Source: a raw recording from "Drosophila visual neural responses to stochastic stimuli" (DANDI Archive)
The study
The authors image neurons of the motion-detection circuit in the optic lobe of living fruit flies during visual stimulation. They alter ion channel expression in single cell types to ask how the timing of excitatory and inhibitory inputs affects the speed tuning of the direction-selective T4 and T5 cells.

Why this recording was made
It is a control (Mi1_ArcLD, female, no manipulation listed), for comparison with flies whose Mi1 neurons express altered channels, such as the sodium channel NaChBac. Mi1 neurons are excitatory medulla inputs to T4. The single grey panel shows two-photon fluorescence (930 nm) of the voltage indicator ArcLight in Mi1, which dims slightly on depolarisation. The clip covers 0 to 59.69 s in 195 frames, each averaging 4 raw frames (raw frames 5055-5834 of 8498), about 0.31 s apart. Times assume the stated 13 Hz; the series header says 3 Hz, taken to be an error. Averaging hides fast signals, and voltage changes may be too small to see. What was shown during the clip is not stored; stripes or uniform flicker are probably stray stimulus light. Frames appear already motion-corrected, which can leave black margins and jumps; no bleaching correction by the preparers; 1 px smoothing, fixed contrast, enlarged 2x. Scale not recorded; orientation may be rotated or mirrored.
Question the movie can be used to ask: does Mi1 ArcLight fluorescence change during the clip, and if so where and when, and can any change be told apart from movement, focus shifts, bleaching or stray light?

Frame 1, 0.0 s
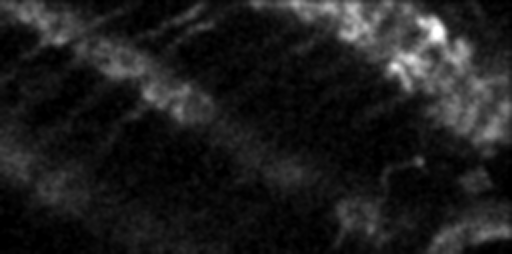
Mi1 neurons carry brightness-increase signals through the fly's medulla, with roughly one cell per visual column. From other work, light lowers glutamate release from L1, relieving inhibition of Mi1. Mi1 then depolarises in a graded way and releases acetylcholine onto T4 dendrites in layer M10, where its timing relative to other inputs helps set T4's direction and speed tuning. This unmanipulated female provides the normal Mi1 voltage behaviour against which flies with altered channels can be judged.

Here ArcLight labels Mi1 membrane in roughly parallel bands joined in places by faint, thin fibres running across the gaps. That fits Mi1 anatomy: stacked arbors near M1, M5 and M9–10, linked by each column's axon. The bands are probably those layers, though the frame does not establish which is which. The strongest band is a knotted mesh of neurites with a few very bright swellings, while the other bands are dimmer and patchier, probably because of differences in membrane density, expression and focal depth.

The arbors look intact, but one frame cannot show whether Mi1 is resting or responding, because bright membrane does not mean hyperpolarised membrane. This is the baseline: depolarisation should appear as slight dimming of the same arbors without a change in their shape.

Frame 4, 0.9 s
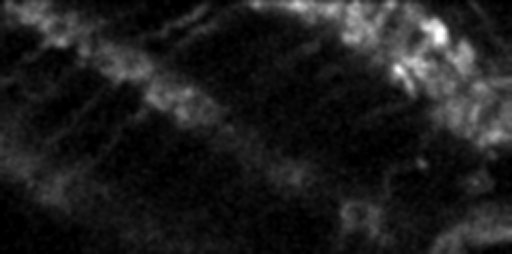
The living brain is moving slightly, and Mi1 shows no voltage response that can be separated from that movement. The arbors and their brightest swellings keep their arrangement but shift together by a small amount, mostly by 0.9 s. Over the same interval, the thin fibre ending in a small bulb, near the dimmer arbors, loses about a quarter of its signal, while the neighbouring patch resolves into a ring of neurites around a dark centre. Several fine fibres crossing between layers, probably Mi1 axons, also sharpen or fade.

Depolarisation would dim the same membrane without changing how sharply it is drawn, so movement, sideways or in depth, fits better than signalling or neurite growth and retraction. Muscle contractions or haemolymph pumping probably nudge the brain this way. Mi1 may still be responding, since ArcLight's small changes could be hidden by the averaging and by this movement, especially in thin fibres, whose signal is also close to the noise.

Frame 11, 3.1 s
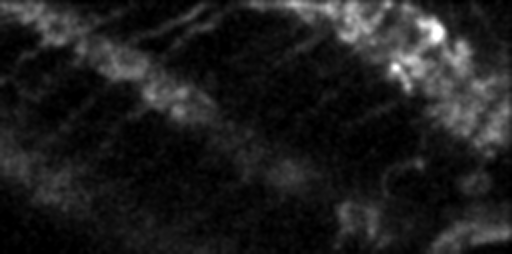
Mi1 still shows no voltage response distinct from movement, though its arbors now brighten briefly. At 1.2–1.5 s the strongest arbor and the middle band both rise by roughly 5–7% above their usual level and then fall back. In ArcLight that is the direction of hyperpolarisation, but it lasts only about three averaged frames while the brain is moving, so a small change in focus could also produce it.

The thin fibre that had faded by 0.9 s is visible again by 1.2 s, falls to about half its usual signal at 2.5 s and returns as a hook ending in its bulb. At 2.5 s the bulb is doubled, as if caught in two places within one averaged frame. The fibre is therefore probably smeared by quick sideways movement of the brain; a neurite could not plausibly retract and regrow that fast.

The strongest arbor keeps its swellings and overall mesh, with no lasting dimming. Graded responses of a few per cent could still be lost among these changes.

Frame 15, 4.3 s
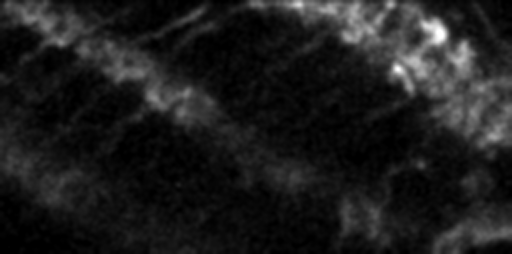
The Mi1 arbors hold their overall signal while the brain makes only small movements, so there is no depolarisation to report. The strongest arbor and the middle band stay within a few per cent of where they were, and their swellings keep their places. A thin fibre entering the strongest arbor becomes clearer by 4.3 s, and the small rounded profile beside the hooked fibre fades a little.

The outer part of the hooked fibre and its bulb persist throughout. Its fainter shaft, nearer the ring, looks broken at 4.3 s, and the ring of neurites seems to close and loosen again. Both are so dim that counting noise alone could open or close such gaps, so they say little about the neurites themselves.

In the strongest arbor, the bright rod keeps its swelling while its tail becomes smoother, probably because slight movement blends its beads together. A small graded Mi1 response could still be hidden here.

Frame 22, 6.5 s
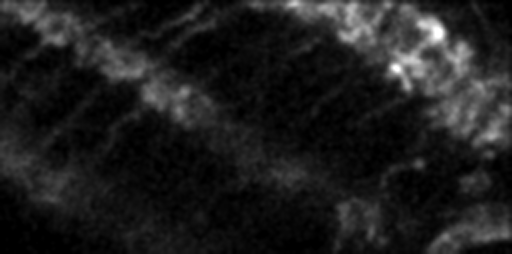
The brain makes one quick sideways excursion here, and Mi1 shows no separable voltage response. At 5.8 s the Mi1 axons between the middle band and the strongest arbor, and the hooked fibre, fall to roughly half their usual signal, and by 6.5 s most are crisp again. The axons beyond the middle band weaken much less.

The strongest arbor loses its fine mesh while keeping its bulk signal. The blur runs along the bright rod, at right angles to the axons, over about the width of the gap between two neighbouring axons. That smears the axons out sideways but leaves the rod's edges sharp. A shared depolarisation would lower the membrane signal and leave the mesh drawn as before, and simple defocus would blur in every direction, so sideways movement within the averaged frame fits best.

At 6.2 s, once the worst smearing has passed, the arbors are all about 4–6% dimmer for a single averaged frame, then recover. That could be depolarisation, but it follows the excursion so closely that a brief focus change is at least as likely.

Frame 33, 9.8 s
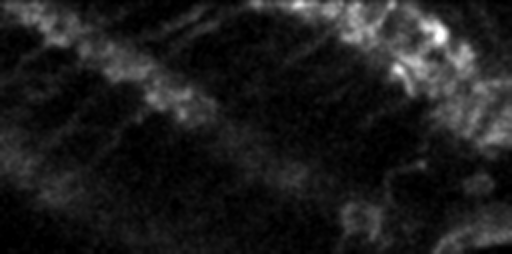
The Mi1 arbors return to familiar views as the brain keeps wobbling, and no depolarisation stands out. By 8.0 s the tissue is almost still: axons on both sides of the middle band are crisp together, and the strongest arbor resolves finely. At 9.2 and 9.8 s the arbor is slightly softer, and the axons nearest it are weaker.

At 9.2 s the long fibre running into the strongest arbor is clearer than usual. The outer hooked fibre keeps its signal while its fainter shaft weakens and then returns. The ring of neurites looks closed around its dark centre again at times, but its top edge is too dim to follow reliably from frame to frame.

A shared voltage change would not sharpen and soften the tissue in this way, so these changes are best read as movement. The strongest arbor keeps its bulk signal and main swellings, within about 2% of its average from 8 s, which argues against a large, sustained Mi1 voltage shift or obvious bleaching by now. Small or brief graded responses remain possible.

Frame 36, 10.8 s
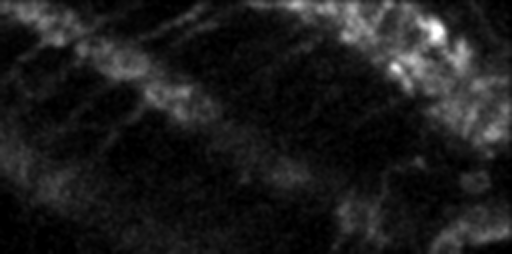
Mi1 membrane dims as a whole here, in the direction expected of depolarisation, but movement overlaps the onset. The strongest arbor falls to about 6% below its average by 10.5 s and stays there at 10.8 s. The middle band dips with it, most deeply at 10.5 s. Unlike the earlier changes, this one is spread over most of both arbors and outlasts a single averaged frame.

The brain also jerks sideways at 10.2 s: the paired axons each look doubled, the arbor's fine texture blurs along the rod, and the outer hooked fibre loses about a third of its signal while its bulb stays bright. By 10.8 s much of the texture has returned and the rod's swelling is compact again, yet the arbor is still dim. Sideways smearing alone therefore does not explain the loss.

A slow shift in depth or a change in light reaching the tissue could dim everything this way, and so could a shared Mi1 depolarisation. Without the stimulus record or a second fluorophore, the movie cannot tell these apart.

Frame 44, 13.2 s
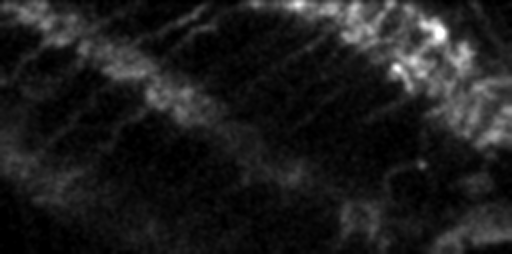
Mi1 membrane stays dim for just over another second and then recovers. The strongest arbor remains about 4–6% below its average until 12.0 s, and the middle band recovers a little sooner. Most of the strongest arbor takes part, as does the stretch of middle band nearest it. By 12.3–13.2 s both are back near their usual level.

This is the best candidate so far for a Mi1 voltage change, because sharpness and brightness come apart: at 11.4 s the tissue is almost still and finely resolved, yet the arbor remains dim. ArcLight dims on depolarisation, so a shared depolarisation lasting about 1.5–2 s would look like this. A slow depth shift without sideways movement, or a change in light reaching the tissue, would too, and nothing here reports the stimulus.

At 13.2 s the strongest arbor separates into distinct strands with dark gaps, and several probable Mi1 axons sharpen with it. Repolarisation would not deepen those gaps, so this is a brief moment of little movement, separate from the recovery in brightness.

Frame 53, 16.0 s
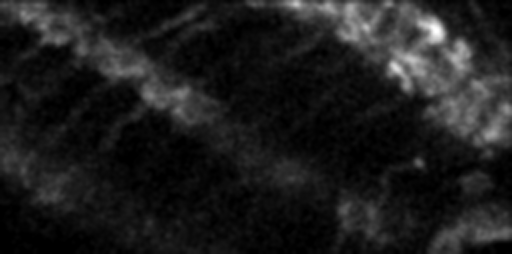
The brain alternates between brief stillness and sideways movement, while Mi1 shows no separable voltage response. The strongest arbor blurs by 13.5 s, but by 15.1 s much the same parallel strands, dark gaps and crossing fibres seen at 13.2 s reappear. So good a match argues for reversible movement, not neurite remodelling.

At 15.4 s the arbor smears again along the direction of the rod, and by 16.0 s several of the probable Mi1 axons between the middle band and the strongest arbor have faded. These fibres lie at right angles to that movement, so they are spread out sideways more than the thick arbors. A small change in depth may add to it. A shared depolarisation would not blur the strands.

The strongest arbor keeps its main swellings and stays within a few per cent of its usual signal, with no repeat of the sustained dimming seen before 12 s and no obvious bleaching. Small graded responses could still be hidden.

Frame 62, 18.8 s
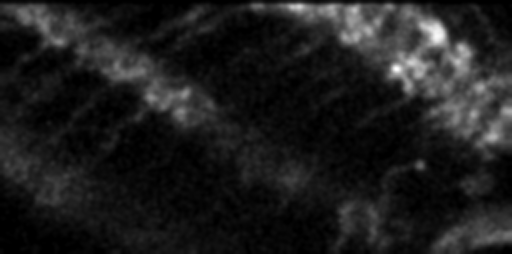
The brain swings through a still moment and out again, and Mi1 shows no voltage response separable from that movement. At 16.9 s the probable Mi1 axons sharpen on both sides of the middle band and part of the strongest arbor resolves into parallel strands. By 17.2 s the strands blur along the direction of the rod and the long fibre weakens, while the arbor's bulk signal hardly changes.

By 18.8 s the arbor sharpens again, and its rod becomes a compact bright swelling with a thinner tail. Movement along the rod blends its swelling into its tail, so this is probably the same neurite seen with less smear, not a different piece of membrane. The paired axons beside the middle band are weak in this same frame, so not all of the tissue is equally still.

Sharp views near 13.2, 15.1, 16.9 and 18.8 s suggest a rhythm of just under 2 s, perhaps from muscle or haemolymph pumping, or a faster movement undersampled by these averaged frames. Mi1 signals at a similar tempo would be especially hard to separate from it.

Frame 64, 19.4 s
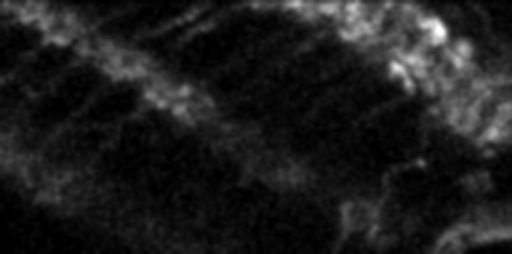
The brain begins to move again within about 0.6 s, and Mi1 shows no voltage response separable from that movement. The rod in the strongest arbor loses contrast by 19.1 s: its compact swelling weakens and joins the tail into a more continuous neurite, with a bead at the end by 19.4 s. Movement along the rod would even out its brightness in just this way, whereas depolarisation should dim swelling and tail together without erasing the difference between them. The arbor's bulk signal stays within a few per cent of its average.

The fibres do not all follow. The pair of probable Mi1 axons beside the middle band nearly doubles in signal at 19.1 s and stays clear, while the long fibre running into the strongest arbor holds at 19.1 s and then softens. Different parts of the frame are scanned at different instants, so a quick movement can smear one region and spare another; slight tilt could do the same.

The hooked fibre can be followed down to one arm of the ring at 19.4 s. The two may be parts of one neurite, or merely overlap.

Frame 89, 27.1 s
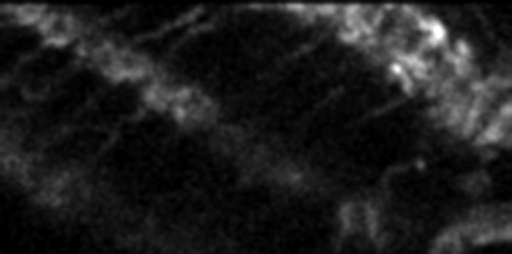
The brain keeps jerking and settling around much the same position in a rhythm of just under 2 s, and Mi1 shows no voltage response separable from that. The strands in the strongest arbor are clearest near 20.6, 22.5, 24.3 and 26.2 s, and at 24.9 s the arbor is strongly smeared along the rod's direction. Repeats this even point to a regular source of movement, such as muscle or haemolymph pumping, though a faster movement undersampled by the averaged frames could look the same.

The rod alternates with the movement, between a compact bright swelling with a weaker tail and a more even neurite. Such repeated reversals fit movement smearing one fixed neurite along its length. The long fibre running into the arbor weakens at times and returns strongly by 27.1 s.

The hooked fibre is hard to follow to the ring's arm at 27.1 s, but its shaft is so faint that this does not settle whether they connect. The main arbors keep their layout and bulk signal, giving no sign of obvious bleaching or a large, sustained Mi1 voltage shift; small graded responses remain unresolved.

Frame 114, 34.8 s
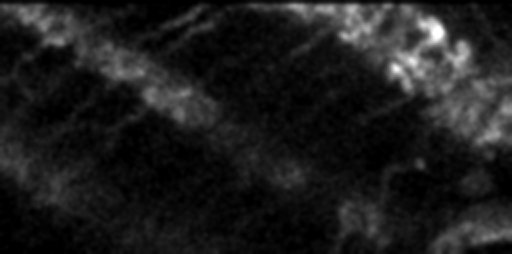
The strongest Mi1 arbor brightens briefly and the brain keeps moving, with no voltage response that stands apart. From about 27.7 to 28.9 s the strongest arbor is roughly 3–7% brighter than average, while the middle band rises only by about 1–3%. ArcLight brightens on hyperpolarisation, but the arbor is also at its sharpest here, so a better view of the membrane is as likely a cause.

By 29.5 s the arbor smears along the rod's direction, the paired axons weaken, and the long fibre loses about half its signal; all have recovered by 33.8–34.8 s. Clear views recur near 30.2, 32.0 and 33.8 s, keeping the rhythm of just under 2 s. By 34.8 s a bright loop around dark gaps is distinct near the rod, while the strands beyond are softer than in the clear views.

The hooked fibre reaches the ring's side at 28.3 s and nearly does so at 34.8 s, so one continuous neurite remains plausible. The ring itself looks closed at times, but too faintly to follow. Bulk arbor signal persists without obvious bleaching, and small Mi1 responses remain unresolved.

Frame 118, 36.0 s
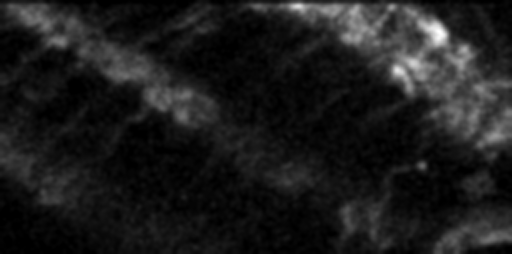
The brain moves, steadies and moves again in under a second here, and Mi1 shows no voltage response separable from that. In the strongest arbor, the loop around dark gaps softens at 35.4 s, is sharply redrawn at 35.7 s and softens again by 36.0 s. The rod beside it keeps step: a smooth neurite at 35.4 s, a compact swelling with a weaker tail at 35.7 s, then smoother again. Movement along the rod would blend and separate its parts like this; depolarisation would dim the membrane without changing its shape.

The sharp view at 35.7 s comes about 1.9 s after the one at 33.8 s, so the rhythm still holds, with quick jerks between the still moments.

At 36.0 s the paired probable axons beside the middle band fall to about two thirds of their usual signal and look doubled, while the hooked fibre and its bulb become crisp. The two regions are scanned at different instants, so one can be smeared and the other spared. The middle band is also about 5% dimmer at 36.0 s and the strongest arbor 3%, but in a single averaged frame that cannot be assigned to Mi1 voltage.

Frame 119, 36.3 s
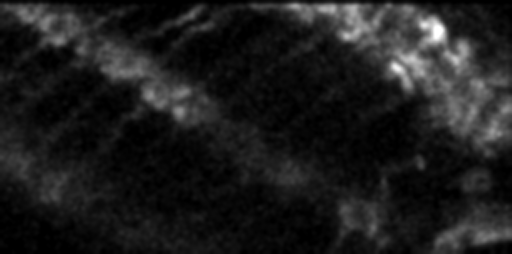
The tissue jerks back within one averaged frame, and Mi1 brightens with no response separable from that movement. The paired probable axons beside the middle band nearly double in signal and return as single crisp lines, while the outer hooked fibre weakens and its bulb is drawn out lengthwise, as if caught in two positions. The bulb has probably not changed; the part of the frame that holds it was recorded while the tissue was moving. A shared voltage change could not sharpen one set of fibres and stretch another.

The middle band is about 11% brighter than in the previous averaged frame and the strongest arbor about 4%. Repolarisation would brighten ArcLight, but this rise coincides with the axons coming into register, so it cannot be credited to Mi1 voltage.

In the strongest arbor a narrow dark gap still separates the rod from its neighbouring neurite. The rounded profile near the bulb shows a brighter rim around a dim centre, as expected if the section cuts across a membrane-labelled process or cell body, though its identity is unclear.

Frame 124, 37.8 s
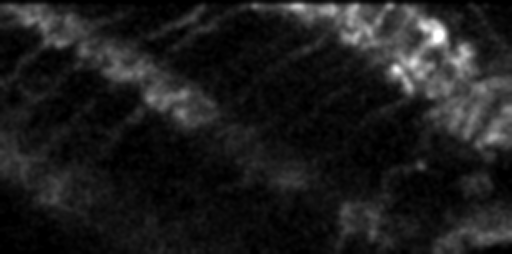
The brain passes into another still moment by 37.8 s, and Mi1 shows no voltage response separable from that. In the strongest arbor, a dark gap opens between the rod and the brightest swelling from 37.2 s, and by 37.8 s the stretch beyond the rod resolves into parallel strands, perhaps processes of Mi1 cells in neighbouring columns. Repolarisation could brighten these membranes but not separate them. The arbor's bulk signal is close to its average.

This clear view comes about 2 s after the one at 35.7 s, in keeping with the rhythm of movement. It also resembles the view at 13.2 s, with strands and gaps in the same places, which argues against steady drift or neurite remodelling over some 25 s.

The hooked fibre is strong at 37.2 s and can be followed to one arm of the ring, then weakens a little by 37.8 s. Comparing well-matched still frames such as these would give the fairest test for small Mi1 voltage changes, which remain unresolved here.

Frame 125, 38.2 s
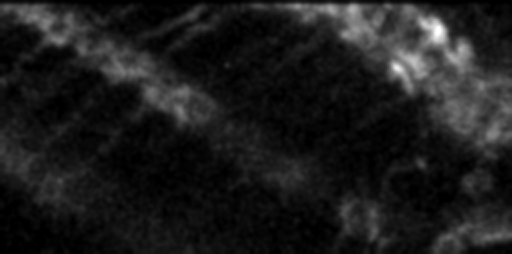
The brain jerks out of its still position within one averaged frame, and Mi1 shows no voltage response separable from this. In the strongest arbor, the parallel strands beyond the rod merge into haze, while the rod's swelling and tail join into one smooth, curved neurite, still divided from its neighbour by a narrow dark gap.

That sharp gap does not rule out motion blur. The rod lies along the direction in which the tissue moves, so sideways movement leaves the rod's edges and the gap sharp while smearing the strands and any fibre that crosses it. The long fibre entering the arbor near the rod, which does cross that direction, loses about a third of its signal; the paired probable axons, scanned at a different instant, stay clear.

The strongest arbor is about 4% dimmer than average and its brightest swelling weakens slightly, while the middle band does not change. A depolarisation confined to one layer could do this, but in one smeared frame the dimming cannot be assigned to Mi1 voltage.

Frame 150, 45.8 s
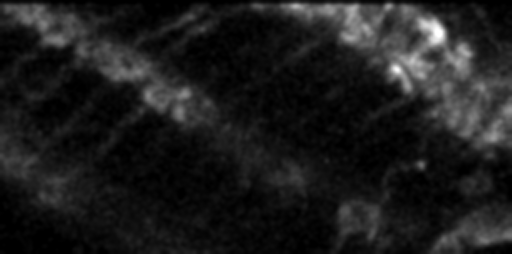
The brain keeps alternating between stillness and sideways jerks, and Mi1 shows no voltage response separable from that. In the strongest arbor, the parallel strands beyond the rod are clearest near 39.7, 41.5–41.8 and 43.7 s, again about 2 s apart, and merge into haze at 40.3–40.6 and around 42.5 s. The rod keeps its smooth, curved shape and flanking gap in the hazy views because it lies along the direction of movement.

The long fibre beside the rod is at its strongest at 41.8 s, still clear at 45.8 s, and runs right up to the rod's tail. The rod may therefore be where one Mi1 axon thickens on entering its terminal arbor, though overlap is possible. The hooked fibre can be followed to the ring's arm in several of the clearer frames, which favours one neurite without proving it.

The brightest swelling has regained its usual signal, so its slight weakening at 38.2 s was not lasting. The bulk signal of both main arbors moves by only a few per cent, with no sustained dip; small Mi1 responses remain unresolved.

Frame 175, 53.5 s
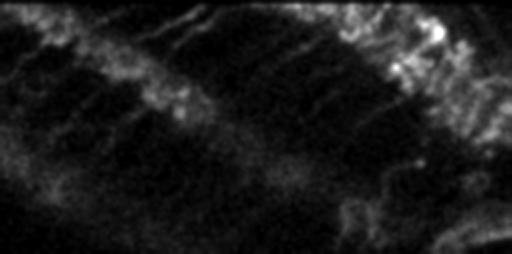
The brain reaches one of its stillest moments at 53.5 s, and Mi1 shows no voltage response separable from the movement before it. The rod in the strongest arbor is a smooth, curved neurite through most of the interval, but by 53.5 s its tail breaks into beads while its swelling stays bright and compact, as in earlier still views. The strands beyond it smear at 49.2 s, are clear again by 49.8 s, soften just before 53.5 s and then reappear with deep dark gaps.

At 53.5 s the paired probable axons, the axons beyond the middle band, the long fibre and the hooked fibre are all crisp together. Reduced movement would sharpen all of these at once, whereas a change in depth should favour some over others. The long fibre weakens around 49.8 s, then returns up to the rod's beaded tail, keeping the proposed axon-to-rod link plausible.

The arbors retain their bulk signal to within about 2% of average at 53.5 s, without obvious bleaching or a large sustained voltage shift; small Mi1 responses remain unresolved.

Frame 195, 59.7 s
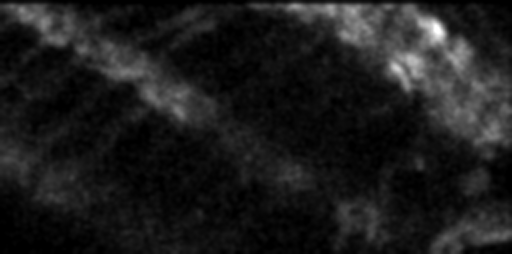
The brain passes through a still view and ends in a sideways jerk, and Mi1 finishes the clip with no voltage response separable from movement. The fine fibres are strong at 57.5 s; by 59.7 s the strands of the strongest arbor merge into haze and the rod becomes one smooth neurite.

At 59.7 s the axons nearest the strongest arbor, the long fibre, the hooked fibre and its bulb all weaken together, much as at 5.8 s, and the strongest arbor dims by about 7%. A shared depolarisation could dim them, but the middle band hardly changes and the dark gaps between arbors brighten slightly, so light is being spread out by movement along the rod's direction. The rod keeps its outline only because it lies along that movement.

The main arbors persist for the full minute, losing about 1% or less over the clip, without obvious bleaching or remodelling. This does not show that Mi1 was silent: its small graded responses would need still, depth-matched frames or averaging over repeated stimuli to detect.

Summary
Mi1 neurons carry brightness-increase signals through the medulla. In other work, light lowers L1's glutamate release, relieving inhibition of Mi1 (PMC6845231), which depolarises in a graded way and excites T4. ArcLight marks their membrane here as parallel bands, probably stacked arbors, joined by thin fibres that are probably axons.

From 0 to 59.7 s the arbors keep their layout, while the brain repeatedly jerks sideways, at right angles to the axons and along the bright rod. In smeared frames (5.8, 24.9, 29.5, 38.2, 59.7 s) strands and nearby axons fade while the rod stays sharp; in still frames (13.2, 16.9, 53.5 s) all resolve. The movement recurs about every 1.9 s. Separately, Mi1 membrane dims by about 5% from 10.5 to 12.0 s and recovers. No neurite growth, damage or obvious bleaching appears.

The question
Fluorescence changes, and most of it can be told apart as movement. In every clearly smeared frame, sideways smear reproduces the strongest arbor better than defocus does, and the thin axons nearest it weaken as the smear grows.

One change stands apart. From 10.5 to 12.0 s the strongest arbor is about 5% and the middle band about 3% below average, over most of their area; no separate stretch as long falls as far in the strongest arbor. It persists in the sharp frame at 11.4 s, so smear is not the cause. A shared Mi1 depolarisation would look like this, but so would a slow depth shift or a change in light reaching the tissue. Shorter rises (1.2–1.5 s in both arbors, 27.7–28.9 s mainly in the strongest) are weaker candidates.

Bleaching is about 1% or less over the minute in these arbors, and no stray-light stripes or flicker stood out. Small or fast responses remain possible, because averaging, movement and the unknown stimulus would hide them.

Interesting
First, the dimming at 10.5–12.0 s lasts longer than the jerks and spans two layers. My confidence that it happened is high; that it is voltage, low. Matching it to the stimulus record, with a voltage-insensitive second fluorophore, would tell.

Second, the movement has a rhythm of about 1.9 s, clearest after 20 s. The same check found no matching rhythm in three other control flies. Muscle or haemolymph pumping is plausible, but a faster movement undersampled by the averaged frames could look the same. I am confident of the movement but not its source; the raw 13 Hz frames, or filming the fly, would test it.

Third, the long fibre meets the rod in the strongest arbor, and the hooked fibre runs from its bulb to one arm of the ring. Both links are also visible when all frames are averaged, which is better evidence than single frames, where the hooked fibre's shaft is close to noise. The rod may be where one Mi1 axon thickens, and the hook and ring may be one neurite, but overlap is possible and the cell type is unsure. My confidence is low to moderate; a depth stack with sparse single-cell labelling would test both.

